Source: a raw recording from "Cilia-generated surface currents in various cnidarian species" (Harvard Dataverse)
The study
The authors filmed live cnidarians of many groups (corals, anemones, corallimorpharians, zoanthids, octocorals, hydrozoans, scyphozoans, cubozoans, a staurozoan) with fluorescent beads, to trace any water movement along the body surface. There are usually three specimens or colonies per species; no treatments or controls are recorded.

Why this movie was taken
It is one of three colonies of this gorgonian octocoral (in general, branches bearing retractile eight-tentacled polyps) in the survey. A concentrated suspension of 63-75 µm beads was applied, when is not recorded. Magnified colour-camera video under red fluorescence lighting: beads are bright dots, clumps or clouds, or discs when out of focus. Cilia are not labelled and no tissue stain is recorded. Orientation and µm/pixel are unknown; glow enlarges beads; the round dark border is the edge of the optics. The excerpt, chosen for a steady view, covers 12.0-61.9 s of a 238 s video: 300 frames, 0.1668 s apart (one in five kept), dark margins cropped. Beads can also move by sinking, leftover flow or the animal's own movements, and can stick in mucus; whole-view shifts and focus or brightness changes may come from the camera or operator.

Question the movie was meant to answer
Do beads move along or near the colony's surface, and if so where, in which direction and how fast?

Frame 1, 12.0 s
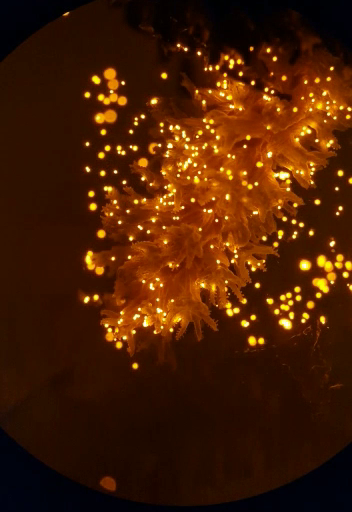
This branch of a gorgonian colony is feeding-ready: its polyps are out and crowd the branch so densely that they hide the axis, and along its edges the tentacles spread with their comb-like side branches (pinnules) visible. In octocorals generally, each polyp is a water-filled sac with eight tentacles around a mouth. Internal water pressure holds it open, muscles retract it, and canals through the shared tissue link it to its neighbours. Gorgonians mostly rely on ambient flow to bring food to the pinnules, while strong cilia in a groove of the pharynx, the siphonoglyph, drive water into the gut. Whether cilia on the outer surface also move water here is what the beads test.

The beads already lie over the tentacles and between polyps, with clumps in some gaps, so the colony has met the suspension without wholesale retraction. Those on the tissue may be held by mucus or pinnules, or simply resting there. Others surround the branch, and the large blurred ones lie at other depths, so they do not report flow at the surface. One frame cannot show motion. A ciliary current should carry neighbouring beads along consistent paths relative to the tissue, whereas sinking, leftover flow or tentacle bending should move them differently.

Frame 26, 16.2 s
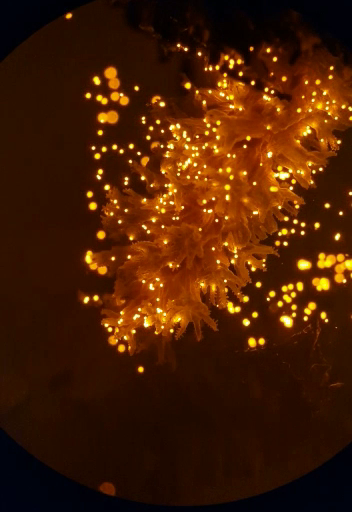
Water is carrying some beads past this branch while the polyps stay expanded and their tentacles barely shift, so tentacle bending or contraction cannot explain the motion. A few beads cross over the central polyps toward the branch edge by the bright bead clump, the fastest covering roughly a tentacle's length in 4 s at a steady pace. Another, on the opposite side, closes on the upper polyps at a similar speed, and smaller drifts there also run toward the branch. Beyond the clump-side edge, several beads creep outward.

Because beads approach on one side and leave on the other, leftover flow passing across the colony is the simpler explanation. Ciliary help at the surface remains possible, as the moving beads' height above the tissue is unknown. Most beads among the tentacles keep their places, which favours mucus, pinnules or simple resting. The large blurred beads beside the branch hardly move, so the flow is not uniform; they may rest on a surface or lie in slower water.

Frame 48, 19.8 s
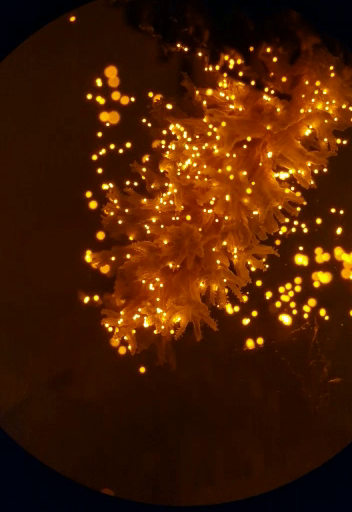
Water around this branch is moving in more than one direction, and the colony stays expanded as it does. The stream across the polyps persists. One bead on the far side passes onto the upper polyps, and another crosses the central polyps toward the clump-side edge, each covering about a tentacle's length in 3.6 s. Near that edge, one bead of an overlapping pair carries on over the tentacles while its partner shifts far less, so the two are probably at different heights or one is held.

Beyond that edge, one bead continues outward while nearby beads, including the large blurred clusters, drift more slowly along the branch toward the upper polyps. So those clusters are not simply resting, as I suggested earlier. Layered leftover flow, perhaps an eddy beside the branch, fits this better than one ciliary current, though weak ciliary transport at the surface isn't excluded. Most beads among the tentacles stay put, and no tentacle visibly folds around one, so passive retention explains them without active capture.

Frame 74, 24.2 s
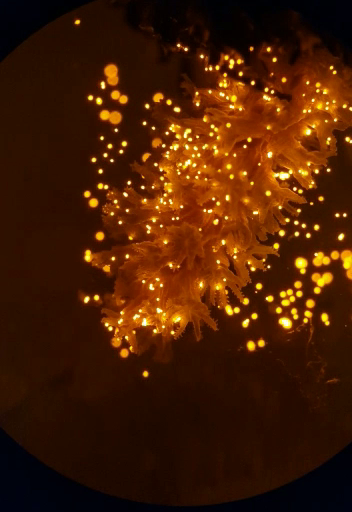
The crossflow over the colony continues while the polyps stay expanded and inactive. Two beads keep moving across the central polyps toward the clump-side edge at steady speed. The faster covers roughly a tentacle's length in 4.4 s, and a third passes beyond the tentacle tips into open water. On the opposite side, beads near the upper polyps keep approaching. The travelling beads pass many stationary ones without sticking or being seized, so they probably ride above the tentacles and mucus rather than in a thin ciliary layer on the epidermis.

Outside the clump-side edge, the slow along-branch drift has changed: most beads and clusters now slip slightly away from the upper polyps, while the tissue and its beads hold position. A reversal favours unsteady leftover water movement, perhaps with some sinking, over a fixed ciliary current. The apparent clusters also rearrange, so their beads probably lie at different depths. Ciliary transport close to the tissue remains untested by these higher beads.

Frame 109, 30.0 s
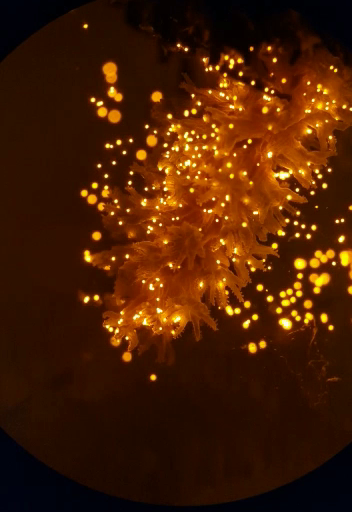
A polyp on the approach side now handles a bead, so the colony is not simply passive. A sharp bead that had been drifting toward the branch reaches the tip of a tentacle that already carries another, at about 24.5–25 s, and stays there instead of passing on. Over the next four seconds the tip curls inward, taking the older bead deeper into the crown, and it is still hooked at 30.0 s. Sticking followed by muscular bending is the likely sequence. It resembles a feeding movement, but neither bead is seen at a mouth, and the other polyps hold still.

Around the branch, water moves in opposite directions at different depths. On the approach side, the other sharp beads drift toward the polyps, while the large defocused ones slide outward. Two of these emerge from behind tentacles that had partly hidden them, so they lie deeper. On the clump side, several blurred beads creep the same way, toward the branch, under a crossflow that still carries beads over the upper and central polyps. My earlier picture of flow simply passing across the colony was therefore incomplete; a return flow in the vessel, from leftover stirring or perhaps warming by the lamp, would probably do this. No surface ciliary stream is evident, though a weak one could be masked.

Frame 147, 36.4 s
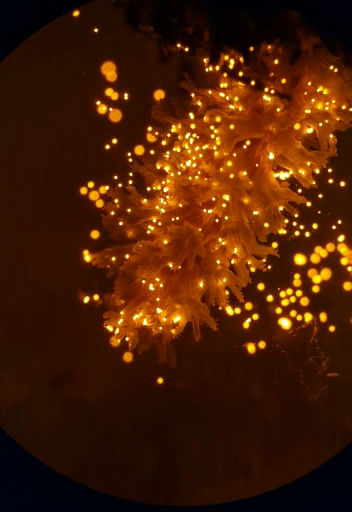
The crossflow continues over a colony whose polyps stay expanded. The approach-side tentacle that curled around its beads stays hooked for most of the interval, with one bead still at its tip and the other beneath the arch, so they are held but not swallowed. One bead glides over the upper polyps toward the clump-side edge at a nearly constant rate, covering about a tentacle's length in 6.4 s. It is blurrier than the pinnules it passes in front of, so it probably rides above them, beyond the thin layer that epidermal cilia would drive most directly. A second crosses the central polyps more slowly, and another beyond the branch tip drifts the same way without touching tissue, favouring background flow.

Many large defocused beads on both sides now shift slightly toward the upper polyps, while the tissue and most beads on it stay fixed. This weakens my simple picture of opposed circulation; unsteady, depth-dependent flow fits better. On the approach side, a tentacle comes into clearer view beside the upper polyps, probably swaying or slowly extending. No bead is seen reaching a mouth, so feeding remains undetected.

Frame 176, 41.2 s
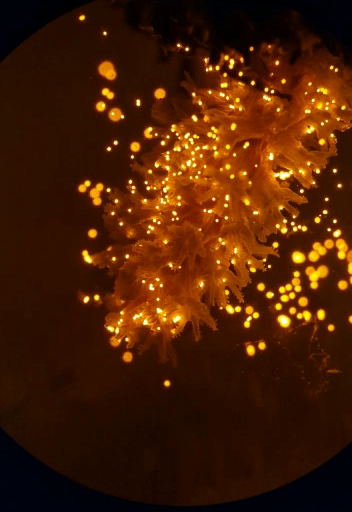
The approach-side tentacle that had hooked around its beads now slowly straightens. By 41.2 s it points outward again, with a bead still at its tip, so it has neither swallowed nor shed that bead. The curl took about four seconds and the straightening is at least as slow, as expected if muscle relaxes and internal pressure re-extends the tentacle. The other polyps stay expanded, and most beads on the tissue keep their places.

Above them, one bead crosses the upper polyps toward the clump-side edge, covering about a tentacle's length in 4.8 s at a steady rate, and another crosses the central polyps somewhat more slowly. Sharp beads in open water, on the approach side and beyond the branch tip, drift the same way at roughly a quarter to half the faster bead's speed. Water probably speeds up as it passes over the bulky branch, or the faster beads ride higher. Ciliary help could also add speed, but cilia would not be needed to explain the shared direction.

The large blurred beads on both sides mostly creep the opposite way, away from the branch on the approach side and toward it on the clump side. Opposed, depth-dependent circulation, which I played down in the last note, is therefore supported again, though it is unsteady.

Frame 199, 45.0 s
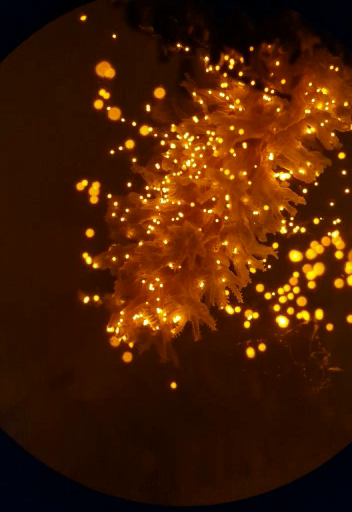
Several polyps on both sides of the upper branch begin to contract together. An approach-side tentacle tip is already drawing in at 44.9 s, and by 45.0 s crowns at the upper clump-side edge and on the opposite side have all changed posture: the clump-side tentacles bunch together and a neighbour swings back, opening a dark gap between them. Their start within about two tenths of a second is too synchronous for tentacles brushed one by one by drifting beads. Flow is an unlikely cause, because free beads keep their speed, and the central and lower polyps stay put. Muscle contraction conducted between neighbouring polyps is more likely, though a shared jolt is possible. A smaller movement comes first: at about 42.5–42.7 s, tentacles of an approach-side polyp midway along the branch twitch and shift a bead they carry.

A bead glides steadily over the clump-side tentacles and into open water just before the contraction, neither held nor deflected. Such contact could have been the trigger, but so could something out of view. Nothing is seen carried to a mouth.

Elsewhere, sharp beads still cross the central and upper polyps at near-constant rates, while the large blurred beads creep the opposite way on both sides. The depth-dependent circulation therefore persists independently of the tentacles.

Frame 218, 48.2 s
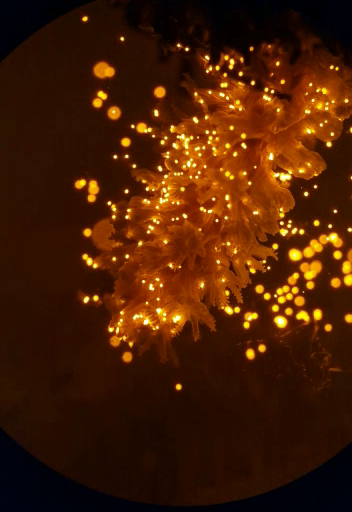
The contraction of the upper polyps completes within about a second and spreads a little farther along the branch. By 45.5 s the fringed tentacles at the upper clump-side edge have rolled their tips inward, leaving smooth, rounded outlines that persist to 48.2 s. On the approach side, the upper crown has closed to a ring, and a polyp midway down follows about half a second later, its tentacles drawing in mostly between 45.5 and 46.0 s and carrying attached beads, which then stop. The fast onset and sustained posture indicate muscle contraction. The central and lower polyps stay open, so the response is partial.

In other octocorals, nerve nets can spread contraction between polyps, and the half-second lag fits conduction; separate bead contacts or vibration could also trigger it. No bead is seen carried to a mouth, so protection fits as well as feeding.

Sharp beads continue steadily across the polyps. A large, very defocused disc, probably a bead, comes into view as the approach-side tentacles draw in and keeps sliding outward long after they settle. Dark pinnule outlines cut into its edge, which places it behind the tentacles, again supporting deeper return flow rather than tentacle pumping.

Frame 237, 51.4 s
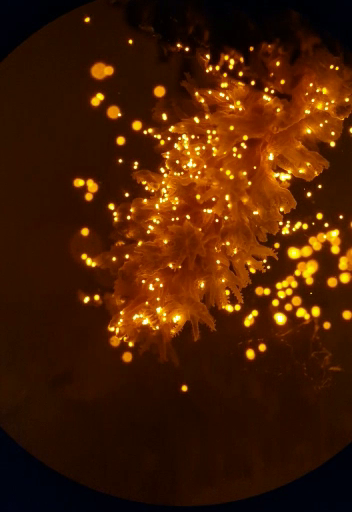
The contracted polyps are beginning a slow, partial recovery. At the upper clump-side edge, the drawn-in tentacles creep outward gradually over the 3.2 s and their tips separate slightly more, and a bead on the neighbouring edge shifts outward too. Beads farther in keep their places, so a whole-view shift is unlikely. The pinnule fringe does not clearly reopen, so this is far from full expansion. The inward roll took only about a second. In polyps generally, muscle contracts quickly, whereas re-extension depends on relaxation and internal water pressure, which would explain the difference. Slight swaying could add to the movement. The central and lower polyps remain open, so the response has not visibly spread further.

The surrounding flow barely registers this. Sharp beads in open water, including the one beyond the branch tip, keep drifting in the crossflow direction, while blurred beads creep the opposite way on both sides. The very defocused disc slides farther outward and fades as it goes more out of focus, so it is moving in depth too. Circulation independent of the tentacles still fits best.

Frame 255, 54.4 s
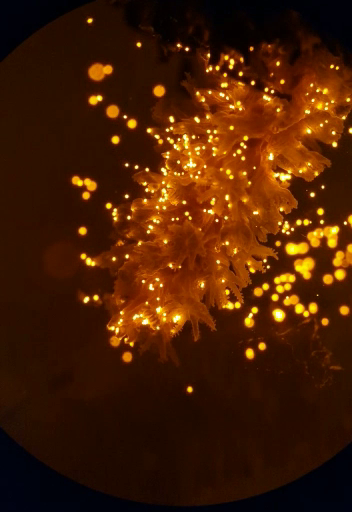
One contracted polyp at the upper clump-side edge is clearly re-extending, though slowly. Its tentacle tips have moved outward again and separated, notches reappear along their margin, and by 54.4 s it has regained roughly half the reach it lost. Its neighbour lower on the same edge lags and stays rounded. Muscle tone probably lingers differently in each polyp while internal water pressure re-extends the tentacles. The central and lower polyps remain open, and no further contraction appears.

The two-way water movement persists. On the approach side, one sharp bead pulls away from a close neighbour and heads toward the branch while the neighbour barely moves, as expected if they lie at different heights or the slower is held. On the clump side, a small sharp bead moves outward past blurred beads creeping toward the branch and upper polyps. Depth-layered background flow explains this without a surface ciliary stream.

The very defocused disc now moves outward about ten times faster than the other blurred beads, and faster than the beads crossing the polyps. Since tentacle tips cut across it as it emerged, it came from behind the branch, so the deep return flow can be at least as fast as the crossflow there.

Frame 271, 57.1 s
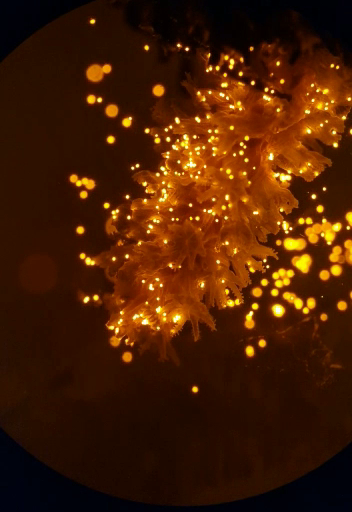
Deep water is carrying another bead out from behind the branch. A curved, hooked outline appears on the approach side about midway down, from about 55 s, and grows outward to 57.1 s. It is the leading edge of a strongly defocused disc: its outer rim is smoothly round, while dark pinnule shapes of the tentacles in front notch its inner side. A fainter disc begins to show lower on the same edge. The tentacles there, and most beads on them, stay put, so this is return flow beneath the colony and not a tentacle bending.

At the upper clump-side edge, the better-recovered polyp edges out a little more, its tentacle tips separate and notched, while its lower neighbour stays rounded. No further contraction appears, and no bead is seen carried to a mouth.

Sharp beads in open water, including the one beyond the branch tip, still drift in the crossflow direction, and one on the approach side closes on a nearly stationary neighbour by the tentacles. Blurred beads on the approach side creep oppositely. On the clump side, the blurred beads drift toward the upper polyps faster than at any earlier time, then stall by about 56–57 s. That surge with motionless tentacles again points to unsteady water movement rather than pumping by the colony.

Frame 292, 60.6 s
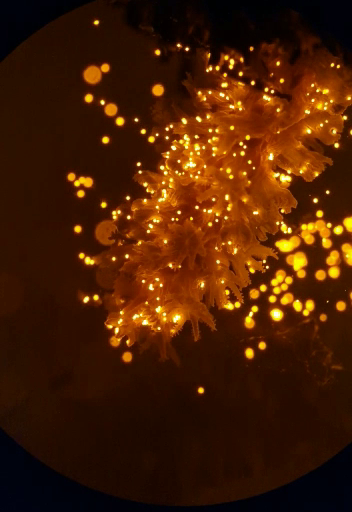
The deeper water is carrying beads outward from beneath the branch, while the polyps nearly hold their posture. The defocused disc on the approach side has slid mostly into view by 60.6 s. Dark tentacle tips still cut into its edge, which places it behind them. The fainter disc just below it has also emerged further, and the very defocused one farther out leaves as it fades. That these discs move at very different speeds suggests they lie at different depths in the same outward-going water.

Sharper beads still go the other way. On the approach side, a small bead separates from a blurred neighbour, heading toward the branch as the neighbour backs off, and the bead beyond the branch tip keeps its drift. On the clump side, the blurred beads have reversed along the branch: having run toward the upper polyps, they now slip back toward the branch tip, though no tentacle moves. The more recovered of the contracted polyps inches out barely further, and most tissue beads stay put. Layered, unsteady circulation therefore explains most of the movement; a surface ciliary stream isn't evident, though a weak one can't be excluded.

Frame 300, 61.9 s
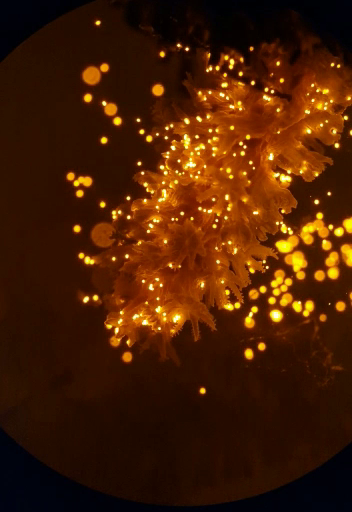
The polyps hold their posture while the water keeps circulating around them. At the upper clump-side edge, one contracted polyp has its tentacle tips spread again but short of their former reach, and its neighbour remains rounded. Neither extends measurably in these 1.3 s, so re-extension is far slower than the contraction was. Beads on the tissue keep their places, held or simply resting, with no visible feeding movement.

Sharp beads still drift in the crossflow direction on both sides and beyond the tip. One nearing the upper branch moves two to three times faster than the tip bead, although no tissue touches it. Blurred beads at the approach edge back away from the branch, and the partly hidden disc slides farther out, still notched by the tentacle tips in front of it.

Neighbouring beads moving in opposite directions beside motionless tentacles again favour layered background flow, probably leftover or thermal. Across this excerpt, beads clearly move near the colony, but no consistent stream along its surface is evident. Weak ciliary flow within the mucus or close to the epidermis remains untested.

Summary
This gorgonian branch holds its polyps open on water pressure and moves them by muscle, while water circulates past them. From 12.0 s, tentacles and pinnules are spread and beads lie among them, mostly stationary, held by mucus or pinnules or simply resting. Other beads steadily cross the polyps from the approach side to the clump side, the fastest covering about a tentacle's length in 4 s. Blurred beads at other depths mostly creep the opposite way on the approach side, while those on the clump side surge and reverse along the branch. From 45.5 s, discs slide out from behind tentacle tips, which shows return flow beneath the branch.

The colony acts more than once. At about 25 s a drifting bead sticks to an approach-side tentacle, whose tip curls inward over some four seconds and straightens again by 41.2 s with a bead still at its tip. At 44.9–46.0 s, after a small twitch at 42.5 s, several upper polyps on both sides draw in their tentacles. Central and lower polyps stay open. By the end one clump-side polyp has regained over half its lost reach and its neighbour about a quarter. The bead drift continues throughout, so tentacle movement does not drive it. No swallowing is seen.

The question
The movie answers this partly. Beads clearly move near the colony. Sharper ones cross the branch from the approach side to the clump side throughout, typically a tentacle's length in 4–6 s. The bead beyond the branch tip drifts the same way, usually more slowly. Blurred beads on the approach side move oppositely (from about 24 s on), mostly at a fraction of that speed, but one deep disc moves outward faster than the crossing beads (51–58 s). Clump-side blurred beads reverse along the branch (16–24 s, 54–60 s). Without a scale, I cannot give reliable absolute speeds.

Transport along the surface itself is not shown: most tissue beads keep their places, and the moving ones probably ride above the tentacles. Layered, unsteady background flow, leftover or thermal, fits best. Weak ciliary flow cannot be excluded. In a stony coral, cilia-driven vortices were only about 0.2–0.5 mm across [PMC7200650], so beads riding higher could miss a similar layer here, and attached beads cannot report it.

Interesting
1. Upper polyps on opposite sides begin to contract within about two tenths of a second, and one midway down follows about half a second later, while central and lower ones stay open. Local conduction through a nerve net could do this; vibration or bead contacts are less likely but possible. I am confident of the contraction and its timing, and unsure of the cause. Touching single tentacles, with and without a neuromuscular blocker, would test it.

2. Contraction takes under a second, but re-extension is incomplete some 16 s later and differs between neighbouring polyps. Slow re-inflation or lingering muscle tone could cause this, and would cost feeding time. I am confident of the asymmetry, but not of the mechanism. Longer filming with repeated stimuli would measure it.

3. One tentacle curls after a bead sticks to it, yet the bead is not swallowed. Gorgonians are thought to rely mainly on passive capture [PMC10038146], so this may be a touch response that stops without a food signal. The curl is clear; its cause is a guess. Offering plain and food-coated beads to single tentacles would test it.

